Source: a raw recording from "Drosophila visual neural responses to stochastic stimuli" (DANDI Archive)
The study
The authors image neurons of the motion-detection circuit in the optic lobe of living fruit flies during visual stimulation, and alter ion channel expression in single cell types to ask how the timing of excitatory and inhibitory inputs relates to the speed tuning of motion detection. Mi1 is an excitatory medulla input to the direction-selective T4 cells.

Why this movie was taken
It is one of many recordings collected to measure responses of individual cell types, in control and manipulated flies. This is a female control (Mi1_GC6f, no manipulation listed). Mi1 neurons express GCaMP6f, which brightens as calcium rises; two-photon excitation is at 930 nm. There is one fluorescence panel, in greyscale. The clip is an excerpt (raw frames 1581-2360 of 10105), four raw frames averaged per movie frame, about 0.31 s apart, 0-59.69 s, assuming the stated 13 Hz (a series header says 3 Hz, taken as an error). Clip time zero is not stimulus onset; the stimulus during the clip is not stored. Smoothing is 1 px, contrast fixed, gamma 0.9, enlarged 2x. Stored frames appear already motion-corrected, so black margins and jumps can occur; bleaching is uncorrected. Horizontal stripes or uniform flicker are probably stray stimulus light. Scale is not recorded and orientation may be rotated or mirrored. The clip was not chosen for its content and may be uneventful.

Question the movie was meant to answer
Does GCaMP6f fluorescence in Mi1 neurons change over time in a control fly during a visual-stimulus session, and if so, where and with what time course?

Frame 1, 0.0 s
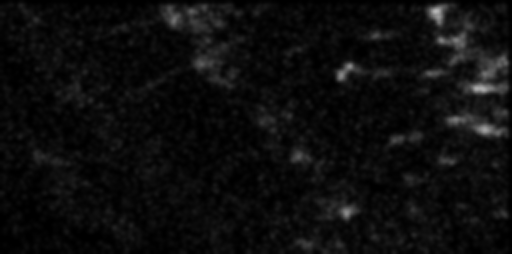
Mi1 neurons carry light-increment (ON) signals through the fly's medulla, with one cell per column and each column viewing one point in space. In other work, photoreceptors drive L1, whose glutamate inhibits Mi1, partly through the chloride channel GluClα. A brightening reduces L1's glutamate release, so Mi1 depolarizes, calcium enters, and it excites T4 dendrites in layer M10. L1 is not the only route: losing GluClα throughout the brain abolishes ON responses, but losing it in Mi1 alone does not, and GABAergic inhibition also contributes (PMC6845231). T4 combines Mi1 with input offset in space and time, so Mi1's time course helps set which speeds T4 prefers. This control recording asks how calcium in unmanipulated Mi1 follows a visual stimulus. Neighbouring columns should respond at different moments if the stimulus differs across space, and together if it does not.

At this moment, GCaMP6f is brightest in short, roughly parallel neurite segments and swellings crowded at one edge of the field, as expected for columnar processes cut by the imaging plane. A dimmer cluster gives off thin neurites, as an Mi1 arbor in another layer would, and spots between the groups are probably varicosities or pieces of shaft. Which medulla layers these are remains uncertain. One frame cannot separate active cells from those that simply hold more indicator or lie better in focus, so this is only a reference for later calcium changes.

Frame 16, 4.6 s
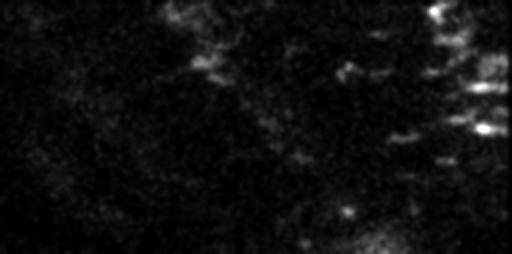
Calcium in the crowded Mi1 neurites probably rose twice, briefly: several segments brighten at 2.5 s, dim by 3.1-3.7 s, then two neighbouring ones reach their highest level so far at 4.6 s. GCaMP6f's dendritic signal halves in about 0.3 s in other neurons (PMC5138832), so such fluctuations fit repeated depolarization, perhaps as inhibition lifts during local brightening, rather than one sustained response. Spacing alone cannot reveal the stimulus rhythm.

The gain is uneven. The two segments and part of the dimmer cluster are brighter at 4.6 s, while the hooked varicosity is slightly dimmer than at the start, which argues against stray light or a common gain change. Columns viewing different points could differ this way.

A diffuse patch at the field's lower edge rises from near background between 1.2 and 2.5 s and then holds a steady plateau. It outlasts the neurite peaks and lacks neurite shape. The varicosity and fine processes beside it keep their brightness as it appears, so it is poor evidence that the imaging plane moved. Its source is unknown, and it is not counted here as a Mi1 response.

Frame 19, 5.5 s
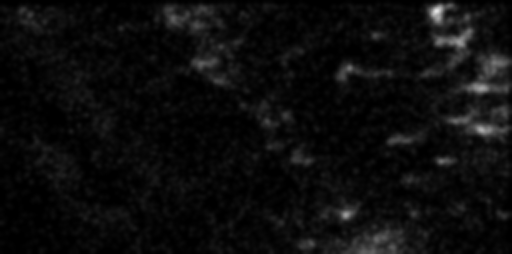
Calcium in the two brightest Mi1 neurites is falling back after the 4.6 s peak, as expected if their depolarization ended, calcium channels closed, and buffers and pumps cleared the calcium. Both stay bright at 4.9 s; the upper one has clearly dimmed by 5.2 s, while the lower keeps a bright swelling until a sharper drop by 5.5 s. By then each has lost about 40% of its 4.9 s signal. The lag, about one frame, could mean neighbouring columns lost their drive at different moments, but a single event is too little to show it.

The fall is graded across the group. The oblique lower arm of the nearby branched neurite drops about as much as the upper neurite, and the swelling adjoining that neurite by nearly a third, whereas the branch's upper arm loses only about a fifth. The oblique arm may therefore belong with the upper neurite rather than with the arm it meets.

The isolated varicosity near the lower edge and the diffuse patch hardly change, so the decline is local rather than bleaching or a common loss of gain. A faint thread also links the hooked varicosity to the crowded neurites.

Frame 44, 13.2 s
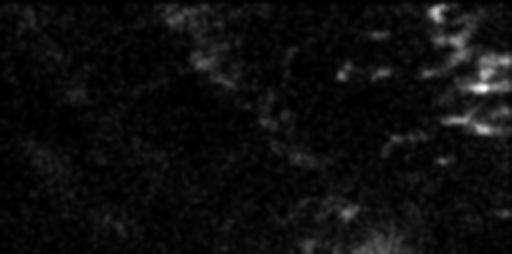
Calcium in the crowded Mi1 neurites probably stayed low for several seconds, then rose again in both main groups. From 6.8 to 10.2 s the upper neurite and the lower pair are comparatively dim; all are brighter by 10.8 s. At 12.0-12.3 s the upper one has slipped back while the lower pair stays bright. From 12.6 to 13.2 s the upper neurite and its adjoining swelling brighten as the lower swelling loses about a quarter of its signal.

Bleaching or stray light would not move neighbours in opposite directions, and columns released from inhibition at different moments because they view different points would. The exchange lasts only two frames and is not far above the frame-to-frame scatter, so it is weak evidence; the shared quiet phase and shared recovery are larger. GCaMP6f's fast decay suggests repeated depolarizations keep calcium high, but no rhythm can be assigned. The diffuse patch holds its plateau without following either group, again unlike these neurites.

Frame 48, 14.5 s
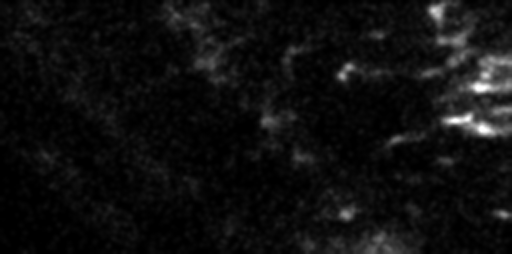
Calcium in the lower pair of Mi1 neurites probably jumps at 14.5 s, while the upper neurite stays high throughout these 1.3 s. The upper neurite's plateau is longer than GCaMP6f's usual decay after a brief event, so its channels were probably still admitting calcium through sustained or repeated depolarization. In the lower pair, the swelling brightens together with the upper neurite at 13.5 s, slips back at 14.2 s, and rises again at 14.5 s. The adjoining segment stays level until its signal nearly doubles at 14.5 s.

The two groups are therefore not locked in opposition. The swelling shares events with both neighbours, whereas the segment's late, steep rise is its own, so they may be compartments of one cell with different calcium entry or members of neighbouring columns.

The hooked varicosity brightens with the segment. The isolated varicosity, the diffuse patch and the dimmer cluster change little, so a common gain change is unlikely, and drive shared by a few processes explains this better than a change of plane.

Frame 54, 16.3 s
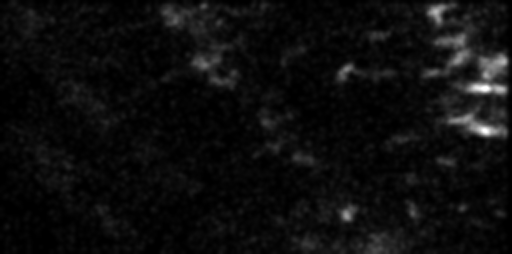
Calcium in the lower segment probably reaches its peak and ends within about a second: it is at roughly twice its earlier level from 14.5 to 15.4 s, weakens at 15.7 s and is back near its 13-14 s level by 16.0 s. The adjoining swelling peaks with it at 15.1 s, dips at 15.7 s and then remains bright. The upper neurite sags from about 15.1 to 15.7 s, then recovers by 16.3 s as the segment stays low. Loss of depolarizing drive in one column while another regains it could produce this exchange, with channel closure and calcium clearance driving the fall.

The thin neurite that runs toward the segment follows the same course, about doubling at 15.1 s and fading by 15.7 s, and so does the hooked varicosity. Probably the thin neurite is the same cell's process, so calcium rose through several parts of that cell together. The isolated varicosity and the dimmer cluster hold steady, which makes a depth change a weaker explanation.

The diffuse patch starts to decline at 15.7 s, more slowly than the neurites, so it is a separate event. A dark margin at 16.0 s marks a small sideways shift, but these falls begin before it.

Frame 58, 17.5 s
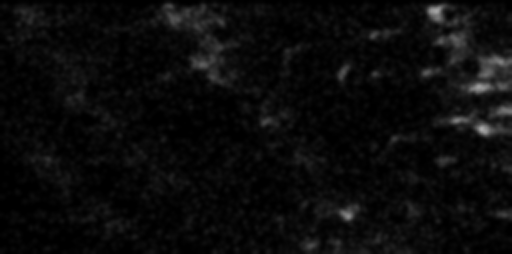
Calcium probably fell in both bright Mi1 groups, ending the active phase that began near 11 s. The upper neurite holds its high level through 16.9 s, then loses almost half its signal by 17.5 s, with its adjoining swelling and the oblique lower arm of the branched neurite dimming at the same time. The lower pair's swelling declines more gradually from 16.6 s, and its partner segment also fades, by over a third, between 16.3 and 16.6 s and then stays low. This order fits loss of depolarizing drive at different times in two columns, followed by calcium clearance.

The branched neurite seems to break apart because its oblique arm loses calcium with the upper neurite, and the hooked varicosity and its thread weaken too. The neurite that appears between the groups from 17.2 s lies at the very edge of the field, where a small sideways shift brings it into view, so its appearance need not mean a new depth.

The dimmer cluster and the isolated varicosity keep their brightness and shape, so neither bleaching, a common gain loss nor a large change of plane is enough. The diffuse patch keeps fading smoothly to near background, on its own slower course.

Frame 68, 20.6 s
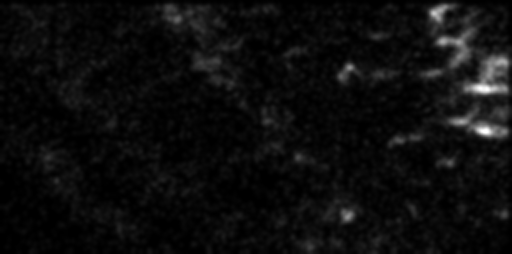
Calcium probably rose again in both bright Mi1 groups, ending in a shared jump. Both reach their lowest level at 17.8 s, after which the upper neurite climbs by 19.1-19.4 s and partly slips back, while the lower swelling stays within its scatter. Between 20.3 and 20.6 s both rise steeply, the upper neurite by about 40% and the lower swelling by about 60%. The top of the group and the branched neurite's upper arm gain slightly earlier, at 20.0 s. A staggered start with a shared finish would fit columns released from inhibition at different times and then depolarized together, although no stimulus record can confirm this.

The oblique arm of the branched neurite rises and dips with the upper neurite, again as if they shared a cell or a drive, so its recovered continuity is better read as returning calcium than as refocusing.

The diffuse patch stays near background and the dimmer cluster loses only a little, while the isolated varicosity nearer the lower edge changes little. A common gain increase is therefore unlikely, and the patch's absence during the strong shared rise shows that it does not report these neurites' calcium.

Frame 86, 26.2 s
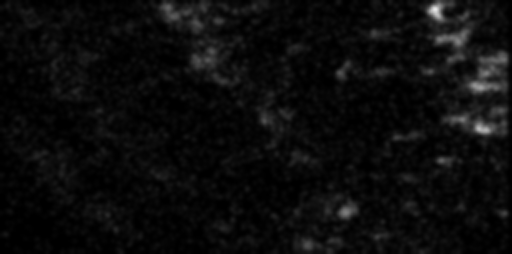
Calcium probably stayed high in the upper Mi1 neurite for about three seconds while the lower pair dipped and recovered, then fell in both groups, upper first. The upper neurite is bright from 20.6 to 23.7 s apart from a one-frame dip, outlasting GCaMP6f's usual decay, so depolarization was probably sustained or repeated. Below it, the swelling weakens from 21.5 s to a low near 22.5-22.8 s, while the adjoining segment has already gained by 22.2-22.5 s; both are strong by 23.4 s. The upper neurite drops at 24.0 s with the pair still high, and the pair weakens only around 25 s. A lag of about a second is well beyond the frame interval, so it is good evidence that neighbouring columns lost their drive at different moments.

The branched neurite's oblique arm and the hooked varicosity dim with the upper neurite, whereas its upper arm changes much less. The dimmer cluster and the isolated varicosity stay nearly level and the diffuse patch remains near background, so bleaching, a common gain loss or a change of plane explains this poorly.

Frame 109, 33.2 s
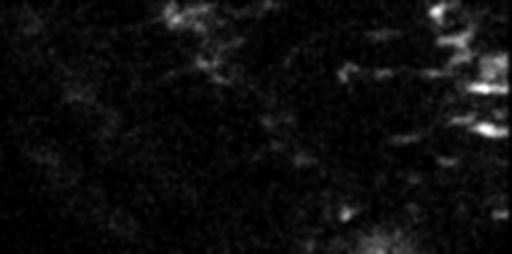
Calcium probably fell to its lowest level so far in both bright Mi1 groups, then rose strongly in both. The upper neurite and the lower swelling bottom out near 28 s, at about a third of their peaks. They recover weakly from 29.2 s, with a brief rise at 30.5 s that also involves the top swelling and the branched neurite's upper arm. They gain in steps from 32.0 s and are very bright at 33.2 s. The lower swelling starts its last climb one frame earlier, but both peak together, as if inhibition lifted from both columns at about the same time. Recovery this strong also argues that bleaching did not cause the preceding decline.

The gain is again local: the segment adjoining the swelling does not follow at 33.2 s. The oblique arm of the branched neurite rises with the upper neurite, in keeping with their shared behaviour so far. The dimmer cluster brightens modestly from 31.7 s, with its own time course.

The diffuse patch returns within about a second at 28.3 s, while everything around it keeps its shape, and then holds steady through both the quiet phase and the rise. It therefore marks neither depth nor the neurites' calcium.

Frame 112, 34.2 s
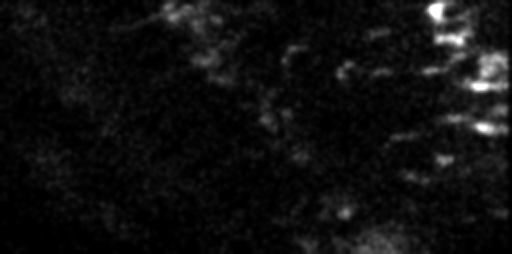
Calcium probably stays high in both main Mi1 groups for this second while neighbours become active. The upper neurite and lower swelling remain bright from 33.2 to 34.2 s, with only a dip near 33.8 s. Because GCaMP6f normally decays faster, this suggests continuing or repeated depolarization rather than the tail of one event. Meanwhile the swelling at the top of the crowded group and the branched neurite's upper arm brighten together, by 33.8 s and further by 34.2 s, each gaining more than half. Their matched course suggests one cell or one shared drive, probably a column relieved of inhibition later than the first pair.

The small segment below the crowded group joins at 34.2 s, roughly doubling in one frame, and a thin process near it lights up in the same frame. The two probably belong to one cell, so this looks like another column becoming active rather than a fine neurite moving into focus.

The hooked varicosity changes little and the diffuse patch and isolated varicosity hold steady, so a uniform gain change is unlikely.

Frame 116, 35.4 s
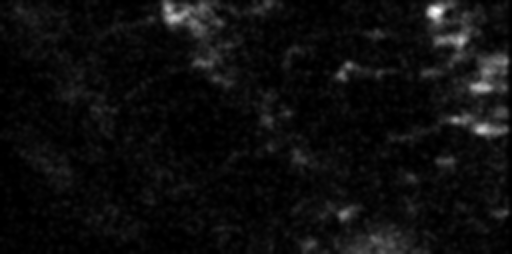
Calcium is probably falling in most of the crowded Mi1 neurites as the long active phase ends. The upper neurite stays bright to 34.8 s, weakens at 35.1 s and drops further by 35.4 s, and the branched neurite follows. The top swelling holds to 35.1 s before it weakens, and the lower swelling fades more gently. The small segment below the group, bright since 34.2 s, also falls from 35.1 s. Waning depolarization, perhaps as inhibition returns, would let calcium channels close and clearance win. The neurites that brightened late do not stay bright correspondingly longer, so the phase ends in several columns within about half a second although it began at staggered times.

The segment adjoining the lower swelling flickers without a lasting change.

The dimmer cluster does the opposite: the part nearest the field's upper border climbs from 34.8 s and is about half as bright again by 35.4 s, while the rest of the cluster stays level. A rise confined to one arbor is probably calcium entering a different Mi1 cell, whose column gains drive as its neighbours lose theirs. The diffuse patch and the isolated varicosity are steady, so no common gain change is involved.

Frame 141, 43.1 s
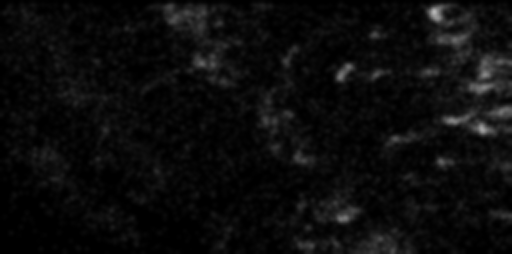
Calcium probably surges in a different Mi1 cell, then later rises briefly in the upper neurite. The part of the dimmer cluster that began brightening near 35 s peaks at 35.7 s, at about twice its 34.8 s level. The thin neurites leaving it on both sides and a faint outer band brighten with it, and all decline in steps until about 39 s. Shaft and arbor rising together is what calcium spreading through one columnar cell across layers would produce. The crowded neurites are falling at that moment, so this is neither refocusing nor a common gain change.

In the crowded group, the upper neurite is already far below its earlier peak by 35.7 s and hovers near that level to 37.8 s, while the lower swelling fades irregularly. The upper neurite then climbs to a plateau at 41.2-42.2 s, with its adjoining swelling and the oblique arm of the branched neurite; the lower swelling gains little. Depolarization limited to one column while its neighbour stays inhibited would fit this.

The upper neurite falls again by 42.8-43.1 s. A neurite at the edge of the field appears as the view shifts sideways, but the fall begins first. The diffuse patch starts a slow decline near 42 s.

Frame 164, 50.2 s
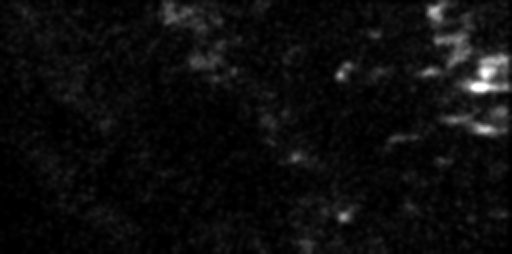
Calcium in the upper Mi1 neurite and its adjoining swelling probably rises in two events, one small and shared, one large and abrupt. From 44.3 to 44.9 s the upper neurite, the lower swelling and the segment beside it all brighten for about a second, so neighbouring columns, or branches sharing a drive, were briefly active together. All then stay modest for about five seconds, the upper neurite dimmest near 49 s.

Between 49.8 and 50.2 s, a single frame step, the upper neurite and its adjoining swelling more than double, to among the brightest levels of the clip so far. The oblique arm of the branched neurite and the small segment near it double too, whereas the upper arm gains less. These pieces have risen and fallen together throughout, so one column, perhaps one Mi1 cell, probably depolarized strongly as inhibition lifted. The lower swelling rises by about half in the same step, so the drive is not confined to that column, but the segment beside it gains little.

The dimmer cluster and the isolated varicosity hardly change, which makes a common gain increase or a shift of plane unlikely. The diffuse patch faded smoothly from 42 to about 46 s and stays absent through the rise.

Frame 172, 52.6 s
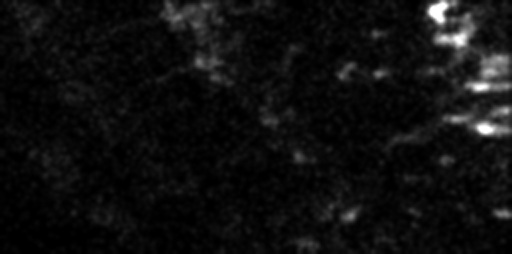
Calcium probably builds up in the top Mi1 swelling while it declines in the upper neurite that had just peaked. The neurite's adjoining swelling dims first, by 50.5 s; the neurite itself stays high to 51.1 s, declines to 52.3 s, then partly recovers. Meanwhile the top swelling climbs from 51.4 s to its strongest level so far at 52.6 s. The lower swelling has been gaining since 50.8 s and is also strongest at 52.6 s. A build-up over about a second suggests continuing or repeated depolarization. Such a handover would fit inhibition lifting from one column as it returns to another.

The branched neurite divides between them: its upper arm brightens with the top swelling, and the process joining the two brightens as well, while its oblique lower arm fades with the upper neurite. The arms have followed these different partners before, so they probably belong to different cells whose processes merely meet in the image.

A spot near the lower edge brightens sharply at 52.0-52.6 s, as another column might. The isolated varicosity keeps its brightness, so neither gain nor a large change of plane explains the pattern.

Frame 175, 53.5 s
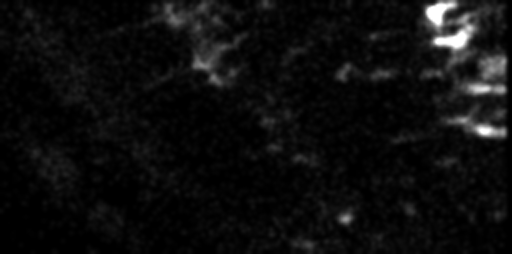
Calcium probably stays high in the top Mi1 swelling and rises in the upper arm of the branched neurite, while a separate, brief event passes through the dimmer cluster. The top swelling remains very bright from 52.6 to 53.5 s, longer than GCaMP6f's usual decay, so depolarization probably continues or repeats. The arm gains a little by 52.9-53.2 s and most by 53.5 s, as does the process joining it to the swelling, which suits one connected cell, although the swelling's core is at display saturation and its own course is hidden.

At 52.9 s the part of the dimmer cluster farther from the field's upper border roughly doubles, stays bright at 53.2 s and falls by 53.5 s. The rest of the cluster does not follow, so this is probably a short calcium rise in another Mi1 cell, and the finer processes seen there are its branches filling with signal.

The upper neurite wavers without a clear trend, its adjoining swelling fades slightly, and the lower swelling weakens only at 53.5 s. The isolated varicosity shifts slightly within these seconds, so some tissue movement is present, but it would not single out one arbor for two frames.

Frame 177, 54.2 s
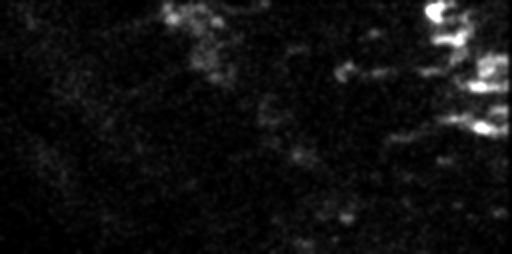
Calcium probably recovers in the upper Mi1 neurite, its adjoining swelling and the lower pair, while the top swelling and the branched neurite's upper arm stay high with a slight dip. The upper neurite brightens by 53.8 s and further by 54.2 s, gaining about a third; its adjoining swelling gains half, mostly in the last step, and resolves into bright lobes. The lower swelling and its partner segment rise over the same two steps. Drive reaching several columns within about half a second, perhaps as inhibition lifts from each, could produce this shared gain.

The upper arm loses about a sixth by 54.2 s, but the top swelling's core still saturates the display, so no lasting fall in that column can be claimed from two frames.

The neurite between the two main groups sharpens at 54.2 s without any wider exposure of the field's edge, so part of its gain may be calcium. The dimmer cluster changes only modestly in brightness. A small depth shift cannot be excluded, but gains that favour the crowded neurites over the varicosity near the lower edge fit calcium entry better.

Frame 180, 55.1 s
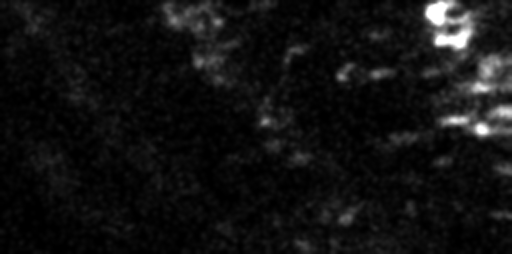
Calcium in the top Mi1 swelling and the branched neurite's upper arm probably climbs to its highest level of the clip so far. The arm is already stronger at 54.5 s and thickens through 55.1 s as the process joining it to the swelling brightens by about half. Continued or repeated depolarization of one connected cell would explain this shared gain, with calcium entry outpacing clearance. The oblique lower arm holds to 54.8 s and then fades with the upper neurite, again suggesting that it belongs to a different cell.

The upper neurite stays bright to 54.8 s, then drops, while its adjoining swelling weakens from 54.5 s. Loss of drive to that column, perhaps as inhibition returns, could cause this. At 55.1 s the lower swelling weakens as its partner segment brightens.

The neurite between the groups brightens sharply at the same moment, but the view shifts sideways and exposes more of the field's edge there, so that gain is uncertain. The arm's progressive rise over four frames, well inside the field, is the better evidence for calcium.

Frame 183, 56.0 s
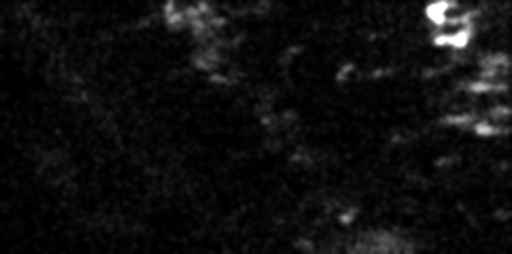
Calcium in the top Mi1 swelling and the branched neurite's upper arm probably stays high while it weakens in the upper and lower groups. The swelling and arm remain bright throughout, now beyond what GCaMP6f's usual decay would leave from one event, so depolarization probably continues or repeats, although display saturation hides modest changes. The lower swelling dims by about a quarter, its partner segment by a third, and the upper neurite and its adjoining swelling drift down as well. Waning drive to these columns, with calcium clearance outpacing entry, could explain this. The neurite between the groups stays bright to 55.4 s and drops by 55.7 s, but it lies at the field's edge, where the exposed width narrows in the same frame.

The diffuse patch, absent since about 46 s, reappears at 55.4 s and reaches its usual plateau by 55.7 s. Its earlier onsets came near 2 and 28 s, so it recurs about every 27 s. No neurite repeats on that schedule, and tissue beside the patch keeps its shape. A regular cycle is unlike random drift of the imaging plane; a rhythmic source, perhaps tied to the stimulus or to the fly, is more likely but cannot be identified here.

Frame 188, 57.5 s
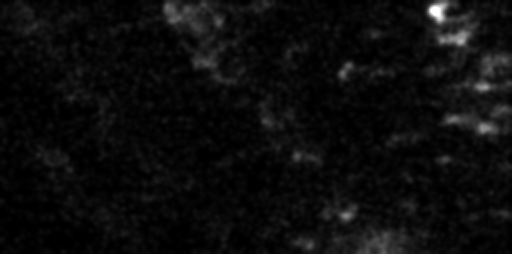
Calcium is probably falling across most of the crowded Mi1 group, ending the long active phase of the branched neurite's upper arm. The arm is very bright at 56.3 s, then dims progressively from 56.6 s, losing half its signal in under a second, to well below saturation by 57.5 s. The process joining it to the top swelling falls in step. The upper neurite and its adjoining swelling hold or gain slightly to 56.6 s, then weaken by 57.2 s. The lower swelling brightens at 56.3-56.6 s before fading. Loss of drive to several columns within about half a second, perhaps as inhibition returns, could explain this nearly shared decline, with calcium clearance overtaking entry. The fall is slower than GCaMP6f's usual decay, so depolarization probably wanes rather than stopping at once.

The main neurites keep their outlines, and the diffuse patch and the isolated varicosity hold nearly steady, so neither focus nor a common gain loss accounts for it. The top swelling shrinks with the arm, but its core still reaches saturation at 57.5 s, so calcium there remains higher.

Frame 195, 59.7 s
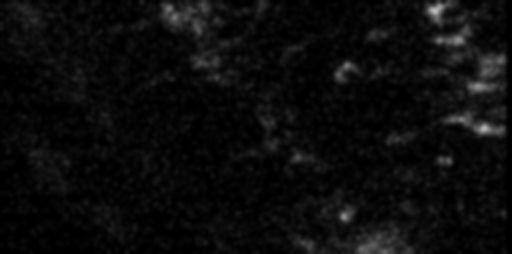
Calcium in the top Mi1 swelling has probably dropped by 57.8 s, a fraction of a second after the branched neurite's upper arm, ending about six seconds of strong signal. Its core leaves display saturation at 57.8 s and then flickers, with one brief return toward saturation at 58.8 s, before ending lower at 59.7 s. The arm also stays modest and flickers. Depolarization probably waned and clearance overtook calcium entry, perhaps as inhibition returned.

The upper neurite and lower swelling are nearly level to 59.1 s, and their small gains at 59.4 s are little more than scatter. The neurite between them fades by 59.7 s as a dark margin covers the field's edge. The diffuse patch and isolated varicosity persist, so the top swelling's decline is not a common gain loss.

Over the clip, the crowded processes sort into sets that rise and fall together: the top swelling with the upper arm, and the upper neurite with its adjoining swelling, the oblique arm and a small segment. The lower swelling shares events with both and with its own partner segment. Such sets probably are single Mi1 cells or columns with common drive. Calcium is the likely main cause, but the missing stimulus record prevents visual or tuning claims.

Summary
Mi1 cells carry ON signals through the medulla, one cell per column. In other work, local brightening reduces L1's glutamate release, lifting inhibition that acts partly through GluClα; Mi1 then depolarizes, admits calcium and excites T4 dendrites. Losing GluClα in Mi1 alone does not abolish its ON response, and GABA also contributes (PMC6845231). Here GCaMP6f probably reported repeated, local calcium rises. The upper neurite and lower pair brightened near 4.6 s, were active from about 11 to 17 s with the lower segment doubling at 14.5-15.4 s, and rose together at 20.6 s; the upper fell at 24.0 s, about a second before the lower. After a minimum near 28 s, both were strong at 33.2-34.8 s, joined late by the top swelling, the branched neurite's upper arm and a small segment. As these fell, one arbor of the dimmer cluster and its shafts peaked at 35.7 s. The upper neurite rose at 41-42 s and doubled in one frame at 50.2 s. The top swelling and upper arm then stayed very bright from 52.6 to 56.6 s and had fallen by 57.8 s.

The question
Partly answered. Fluorescence clearly changes in this control fly, mainly in the crowded neurites and briefly in single arbors of the dimmer cluster, while the isolated varicosity near the lower edge varies little. Processes form sets that change together (top swelling with upper arm, correlation 0.98; upper neurite with adjoining swelling and oblique arm, 0.93-0.94), and the sets differ in timing. Rises can take one frame (0.3 s); active phases last from under a second to about six seconds. Bleaching or a common gain change cannot explain this. Nor does tissue movement readily: sideways shifts alter mainly neurites at the field's edge, and most of the field keeps its shape. Without the stimulus record, the movie cannot show visual responses, latency or tuning.

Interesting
1. The top swelling and upper arm stay bright for several seconds, longer than GCaMP6f's usual decay. Mi1 may sustain depolarization or receive repeated drive. Moderately sure; display saturation hides the true course. Full-range raw data, voltage imaging and recorded light steps would separate these.

2. At 35.7 s one arbor of the dimmer cluster doubles along with thin neurites on both sides and a faint outer band, while the crowded group falls. Calcium probably rises through a whole columnar Mi1 cell across layers. Moderately sure, since one event shows it here, although a similar joint rise of arbor and shafts occurs in another recording of the same fly. Single-cell labelling with fast volumetric imaging would show whether all layers always share the signal.

3. A diffuse patch at the lower edge switches on near 2, 28 and 55 s, rising within a second, holding for about 14 s and fading over several. It recurs every 27 s or so, with no change in nearby tissue. It could follow a stimulus cycle or a slow rhythm of the fly; its source is unknown. High confidence in the recurrence, low in any cause. The stimulus log, a wider field and a calcium-insensitive red reference would test this.

